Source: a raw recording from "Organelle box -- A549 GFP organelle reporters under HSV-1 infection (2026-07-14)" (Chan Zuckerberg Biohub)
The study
Live A549 human lung adenocarcinoma cells, each well carrying one GFP-tagged organelle marker, are left uninfected or given mCherry-tagged herpes simplex virus 1 (HSV-1) at MOI 3 and imaged every 3 h on a spinning-disk confocal.

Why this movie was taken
It is one of 32 infected fields (wells C6, D6) filmed with this marker; 17 uninfected fields (A6, B6) are controls. It was not chosen for what it shows and may be uneventful. Four panels of one field: top left, GFP-tagged ATP1B3 (plasma membrane marker), maximum projection that may not span the cells' whole depth; top right, label-free phase, one plane; bottom left, the virus's mCherry, which fills infected cells, one plane; bottom right, Hoechst (DNA), one plane. Six frames at 0, 3, 6, 9, 12 and 15 h after virus was added; 0.351 µm per pixel. Cells can move, divide or detach unseen between frames. Fluorescence is shown with gamma 0.7 and fixed contrast; the brightest parts can saturate. Bleaching, drift and focus are not corrected.

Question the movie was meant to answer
The record states no specific one; broadly, do the plasma membrane marker, cell shape, nuclei and viral mCherry signal change over 15 h after HSV-1 is added, and if so when and in which cells?

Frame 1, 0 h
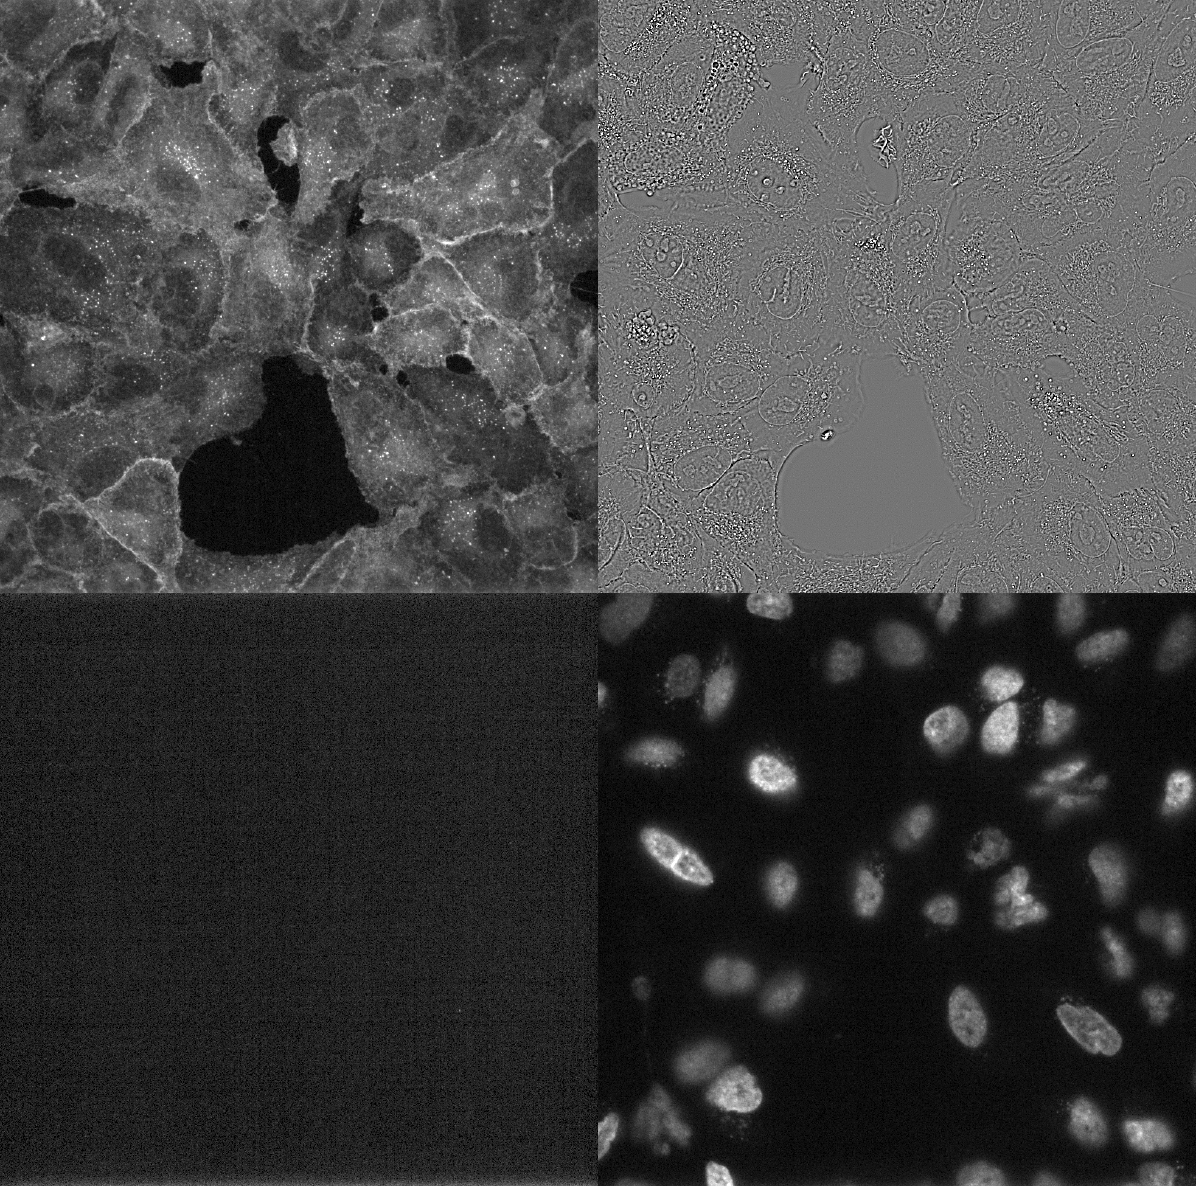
This is a nearly confluent sheet of A549 lung epithelial cells, flat and spread, at the moment HSV-1 is added. ATP1B3 is the β3 subunit of the Na⁺/K⁺-ATPase: it helps the catalytic α subunit fold and leave the ER, and the assembled pump at the surface maintains the ion gradients that set cell volume and membrane potential. The marker therefore follows both the cell surface and the traffic supplying it. Here it covers whole cell faces, strengthens along some cell-cell borders where membranes stand upright or overlap, and marks many intracellular puncta, probably endosomes, lysosomes or secretory carriers. Its level varies from cell to cell.

From other work, HSV-1 fuses with the cell, sends its genome into the nucleus, and over hours takes over transcription, remodels chromatin and the cytoskeleton, and redirects membrane traffic. The experiment asks when that reaches the surface and shape of each cell.

No cell yet shows mCherry above background, as expected before viral gene expression. The sheet already has cell-free gaps, one large, bordered by spread cells. Most nuclei are smooth ovals with nucleoli visible in phase, but several are lobed or fragmented and some have Hoechst-positive specks beside them; these irregularities predate any viral effect and should not later be credited to infection.

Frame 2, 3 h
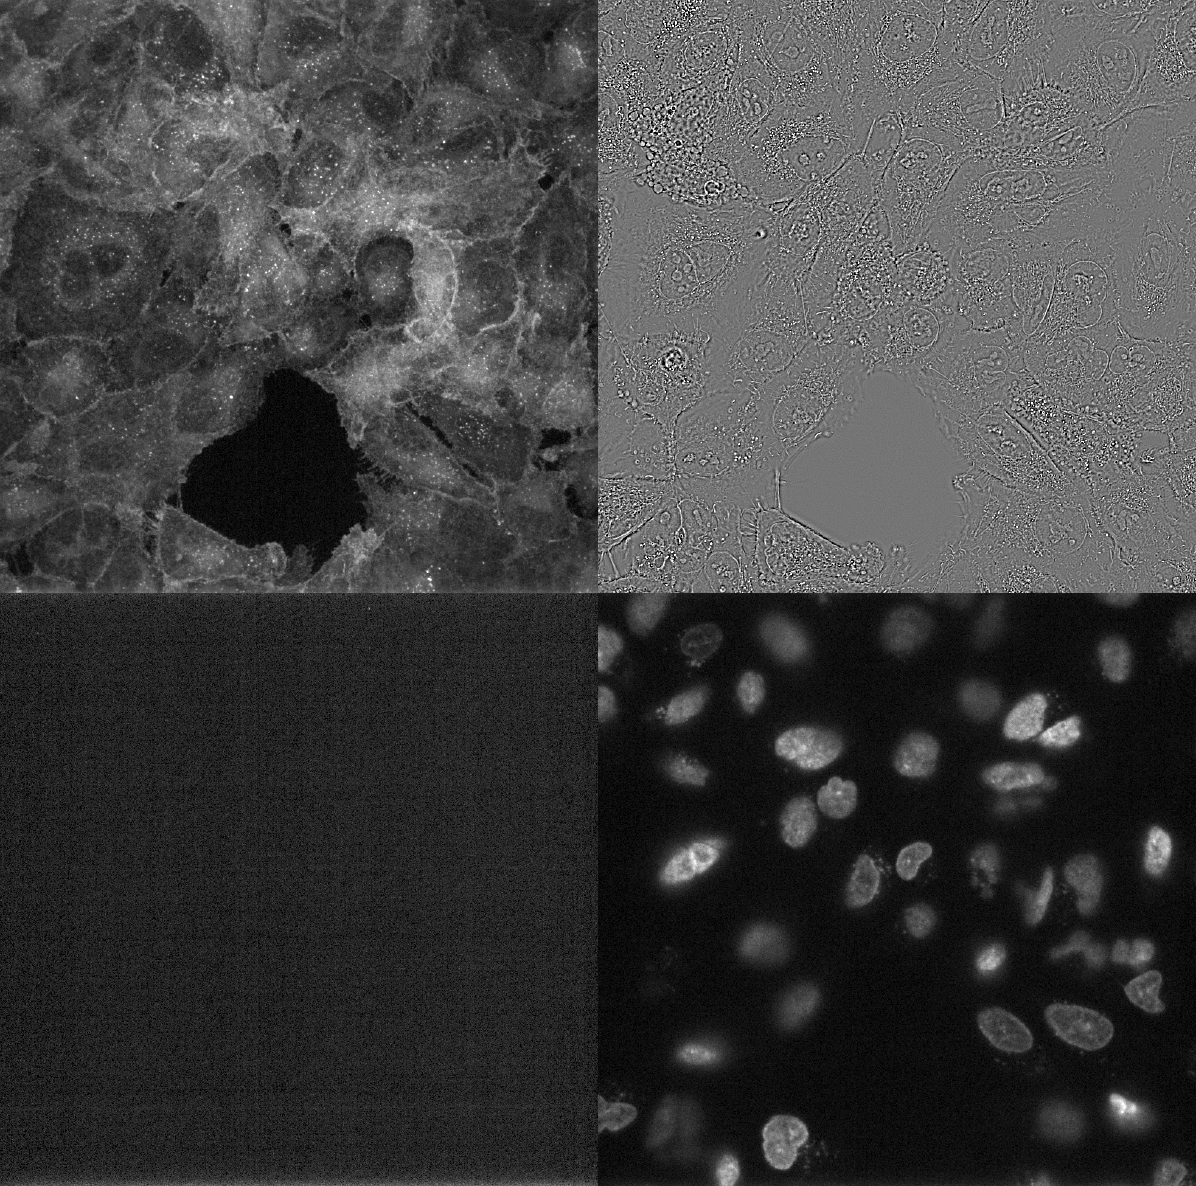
The cells are still behaving as a motile epithelial sheet, with no sign yet that the virus has taken over. They crawl and change neighbours: several small gaps in the upper sheet have closed, narrow slits have opened beside the large gap, and a cell at its lower-left edge, probably the polygonal one seen there earlier, now extends along its base. Fine ATP1B3-marked projections at some edges fit protrusion or retraction. The large gap shrinks only from about 2800 to 2600 µm², so this is mostly rearrangement rather than rapid closure.

ATP1B3 stands out in a band across the middle and right of the sheet, mainly because the rest has dimmed slightly while the band has kept its level. Only a crescent around a rounded cell is clearly brighter than that area was. Membrane folded or standing upright within one optical plane probably explains this better than new pump synthesis.

mCherry remains at background. Virus may already have entered and begun early transcription, but reporter protein has not accumulated detectably. A few nuclei show clearer Hoechst rims; one lower-right nucleus already had one, and focus varies, so this is not evidence of viral chromatin displacement.

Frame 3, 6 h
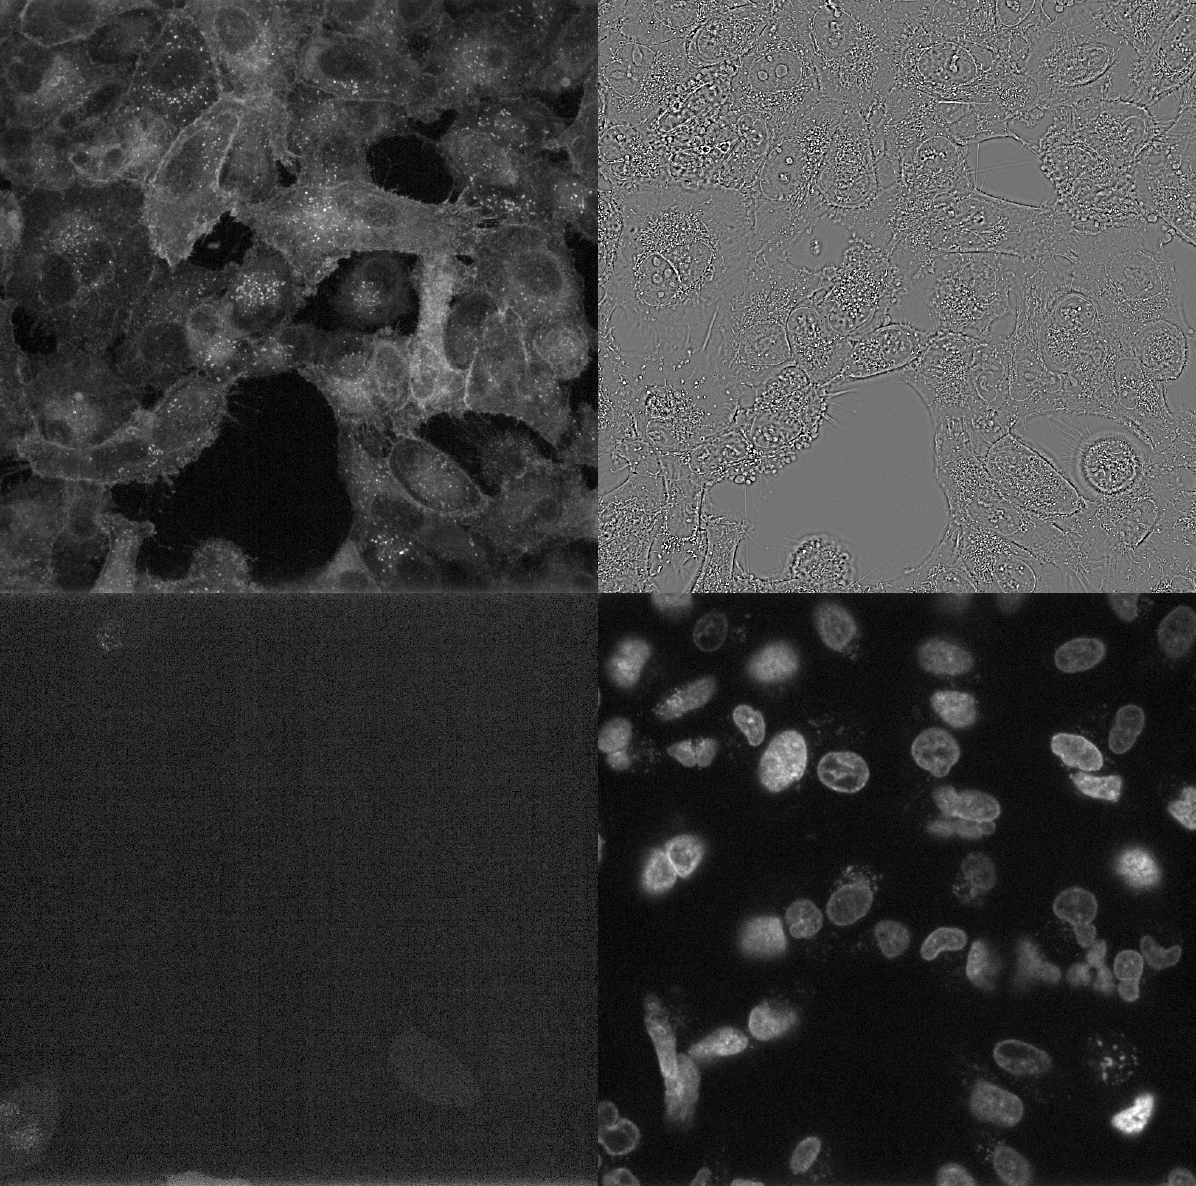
Viral gene expression has now become detectable in a few cells, so they have progressed from entry to accumulating reporter protein. mCherry is faint and diffuse in an oval cell right of the large gap and in a cell at the lower-left corner, which also has a granular signal over its lobed nucleus. Another cell shows at the lower edge, and a grainy patch lies over a dim nucleus near the upper left. Other cells may be infected but below detection.

The oval cell has pulled in from an elongated shape, with ATP1B3 tracing its edge. Its nucleus is pale inside with a Hoechst rim, which fits viral replication compartments displacing chromatin. About a fifth of mCherry-negative nuclei are also rimmed, more than in uninfected fields at this time (5% or fewer), so some of these cells may be infected below detection, though focus varies.

The sheet has loosened: new gaps separate cells, and fine projections at their edges suggest retraction. Most bordering cells lack mCherry, but uninfected sheets close their gaps over the same hours, so ordinary motility is an unlikely explanation. ATP1B3 on the cells has dimmed by roughly a third, somewhat more than in uninfected fields. An mCherry-negative cell right of the oval one has rounded up, with scattered Hoechst specks; death, division and detachment remain possible.

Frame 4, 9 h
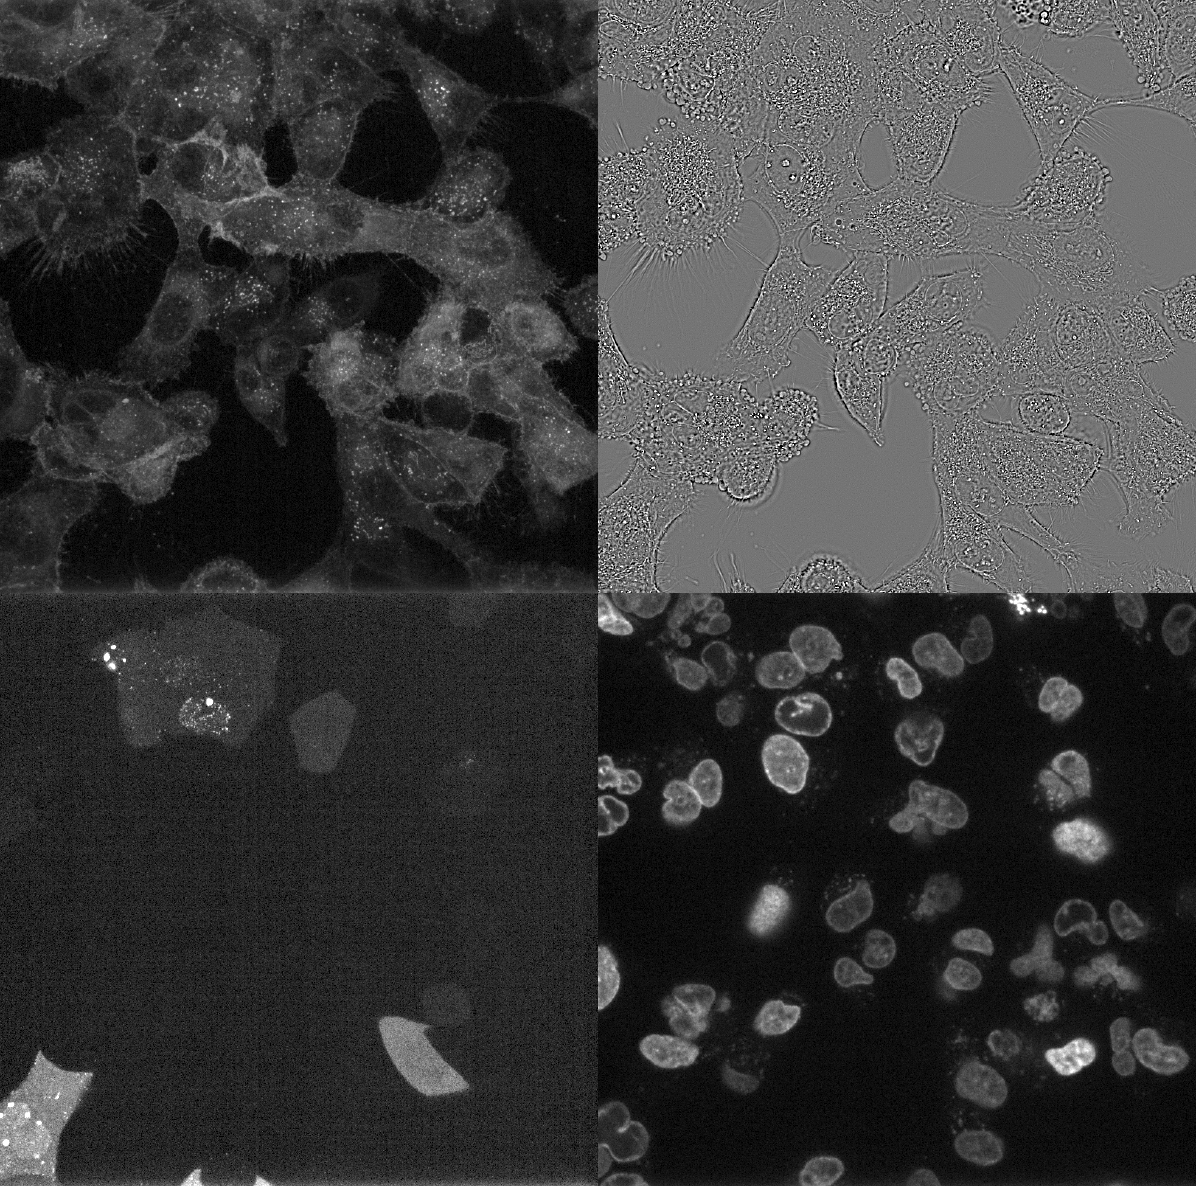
Infected cells have moved from barely detectable reporter expression to strong viral protein accumulation, though each at its own pace. mCherry has risen sharply in the lower-left cell, now with bright bodies over its nucleus, and in the cell right of the large gap, probably the earlier oval one. It newly fills a broad area in the upper left holding several nuclei, which could be neighbouring infected cells or a syncytium, and a polygonal cell beside it. A rounded cell with lumpy chromatin against the bright one, probably the cell that rounded up at 6 h, is faintly positive.

In the upper-left area, grainy mCherry overlies a nucleus whose Hoechst signal is confined to a rim and inner strands. The polygonal cell's nucleus is also partly hollow. Rims now mark roughly 60% of nuclei in mCherry-positive cells and nearly 40% in negative ones, against 10% or fewer in uninfected fields. This strengthens the case for replication compartments displacing chromatin, including in cells still below mCherry detection, although focus may contribute.

The sheet has retracted markedly: gaps have merged, leaving nearly 30% of the field cell-free, and ATP1B3-marked fibres trail from a large cell at left. The number of nuclei has not fallen, so cells are contracting rather than leaving. Many retracting cells lack clear mCherry, so sub-threshold infection or lost neighbour contacts may drive this; uninfected sheets are nearly closed by now. ATP1B3 has dimmed equally in positive and negative cells. Compact, bright Hoechst fragments at the top edge suggest a dead cell.

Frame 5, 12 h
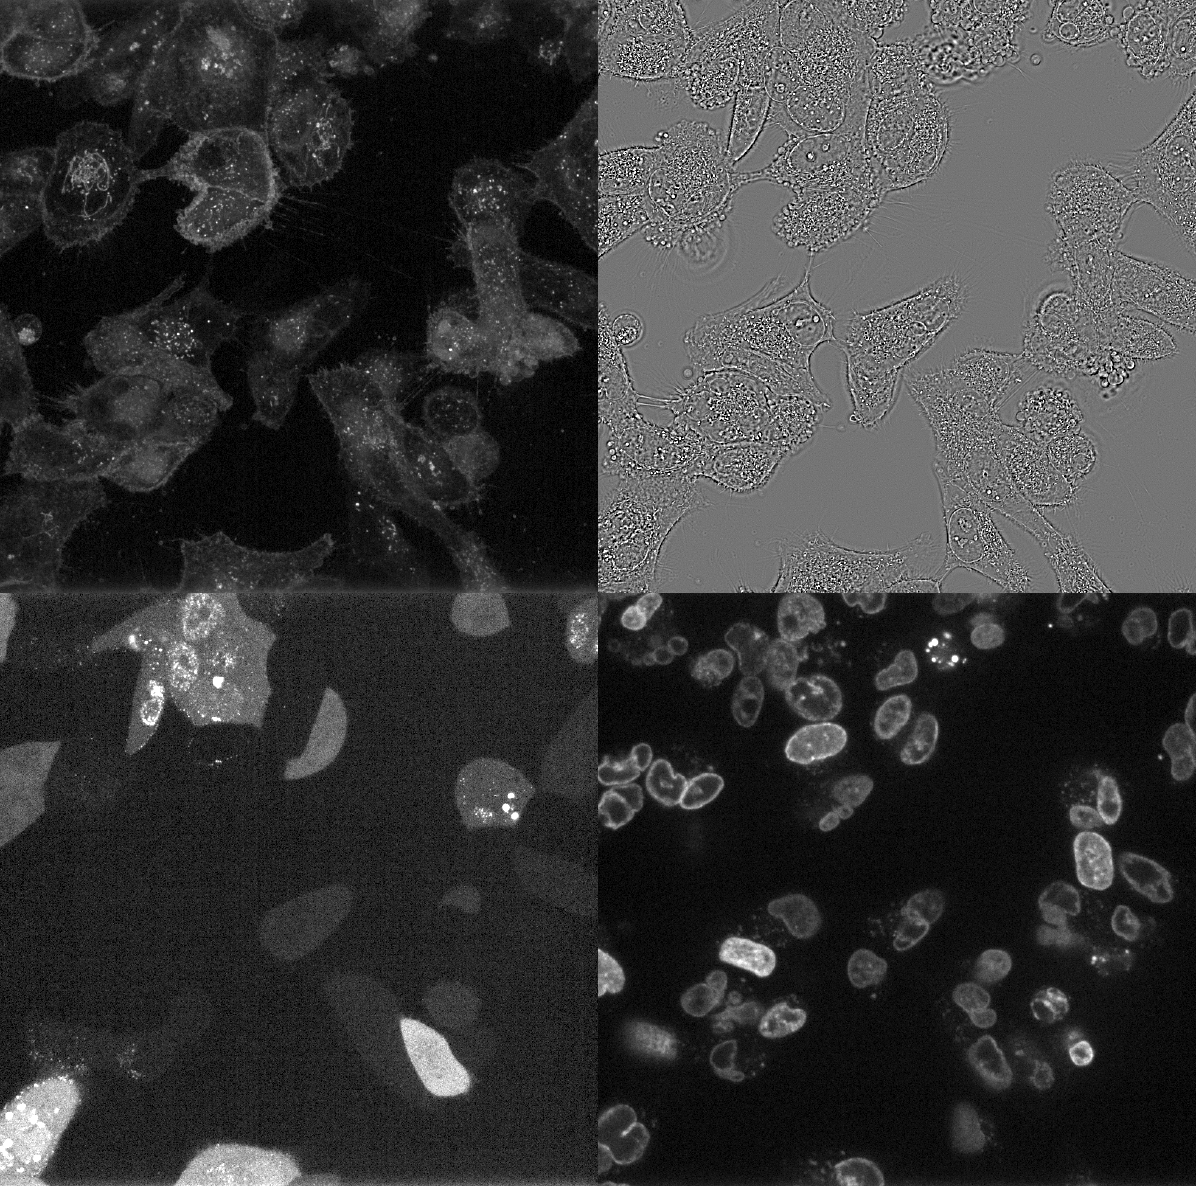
More cells now make detectable viral protein: the 9 h cells have accumulated more mCherry, and several others, including some at the left and right edges and a rounded one at the upper right, have become positive, bringing it to over two-fifths of nuclei. Within the upper-left group, grainy mCherry coincides with three nuclei, fitting viral protein gathering at sites of replication or assembly, although the tagged protein is unspecified. Its shared diffuse signal still leaves syncytium versus close neighbours open.

The sheet has broken into islands. The band of cells bridging its middle is gone, and thin ATP1B3-marked fibres span part of the space. The field holds almost as many nuclei as before, so most cells have probably contracted or moved into islands rather than detached.

A contracted cell at left with little mCherry shows a perinuclear ATP1B3 tangle, probably tubulated or folded membrane, and its two nuclei are already hollow, so nuclear change can precede detectable reporter. The clearly positive crescent-shaped cell holds similar ATP1B3 tubules, so they are not peculiar to mCherry-low cells. ATP1B3 has dimmed by well over half, equally in positive and negative cells and far more than in uninfected fields, so bleaching alone is an unlikely cause.

At right, an mCherry-negative blebbing mass beside Hoechst fragments suggests death. Beside the brightest mCherry cell, a rounded neighbour has a compact, bright-rimmed nucleus but looks intact in phase.

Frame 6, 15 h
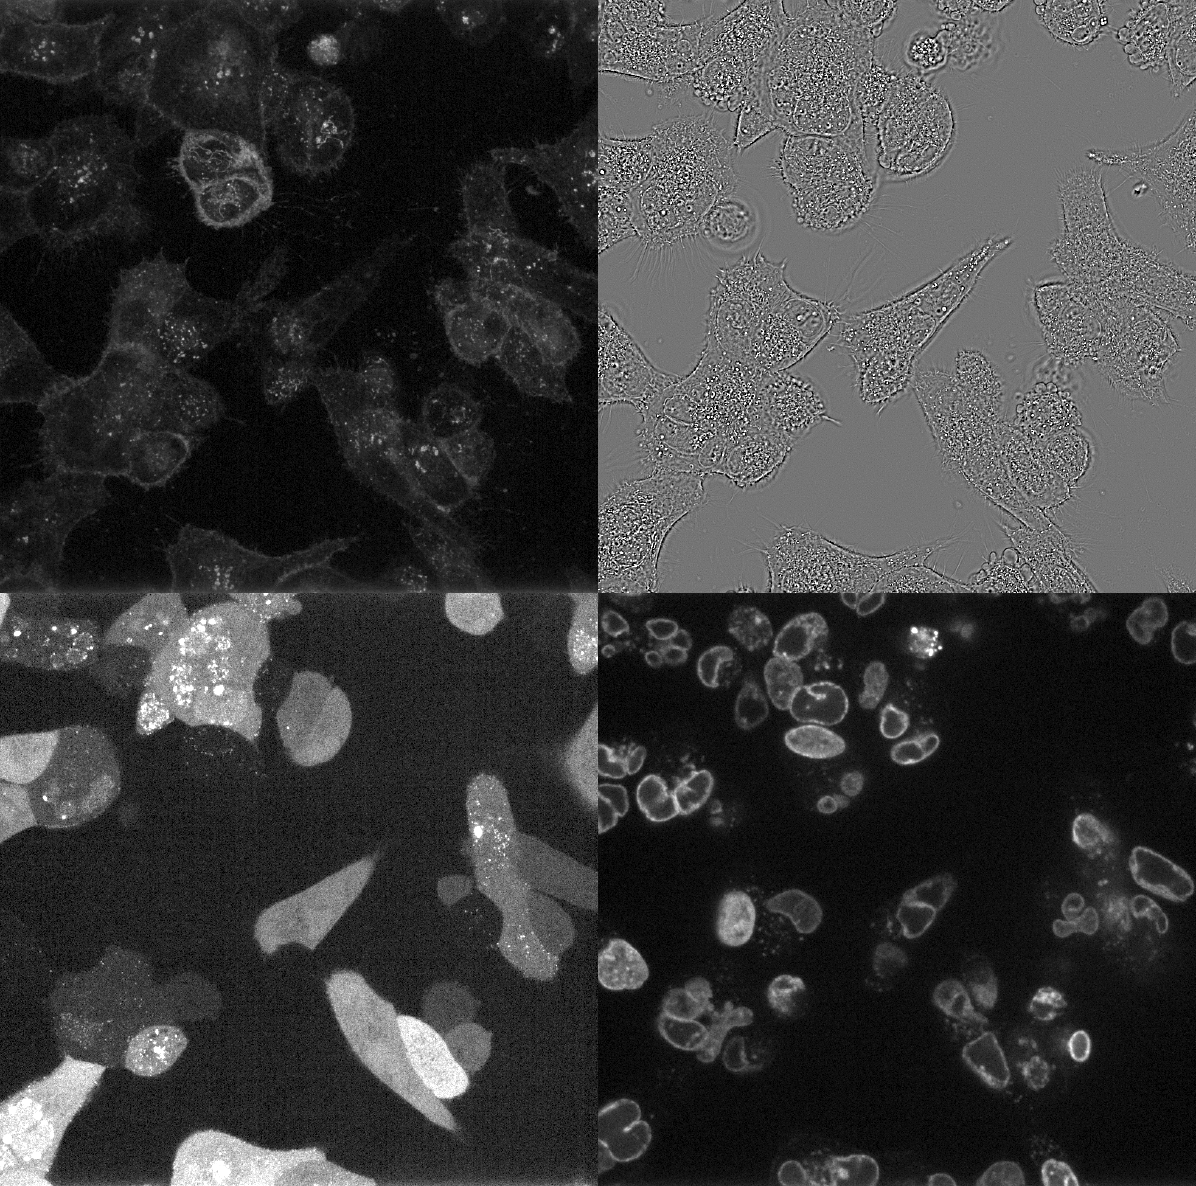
Viral gene expression has reached most remaining cells, roughly four-fifths of nuclei. Late starters are catching up: the elongated central cell and the long cell beside the brightest one have risen from faint to strong mCherry, and the rounded cell with the compact nucleus has turned positive. At right, the formerly rounded positive cell has elongated, and its signal now runs into a column that was negative, through fusion or the neighbours' own infection; the blebbing mass below it is no longer seen. By contrast, the crescent-shaped cell's newly positive neighbour keeps a distinct level, so those two appear separate.

In the upper-left group, mCherry grains have become larger bodies over the nuclei, fitting continued viral protein assembly or aggregation. Nuclei of the long cell and a positive cell at the right edge now have emptier interiors inside Hoechst rims, while two bright, filled nuclei lie in mCherry-low cells. Across the field, rims mark about 70% of nuclei in positive cells but only two of nine in negative ones. This strengthens the link to chromatin displacement.

ATP1B3 on the cells has fallen further, to between a quarter and a third of its starting level, whereas uninfected fields keep at least about two-thirds. A contracted mCherry-low cell is brightest, with folds or tubules inside. The left cell's tangle has gone as mCherry rose, but the positive crescent-shaped cell still holds its tubules, and bright ATP1B3 threads and clumps mark the positive column, so these structures do not simply disappear with expression.

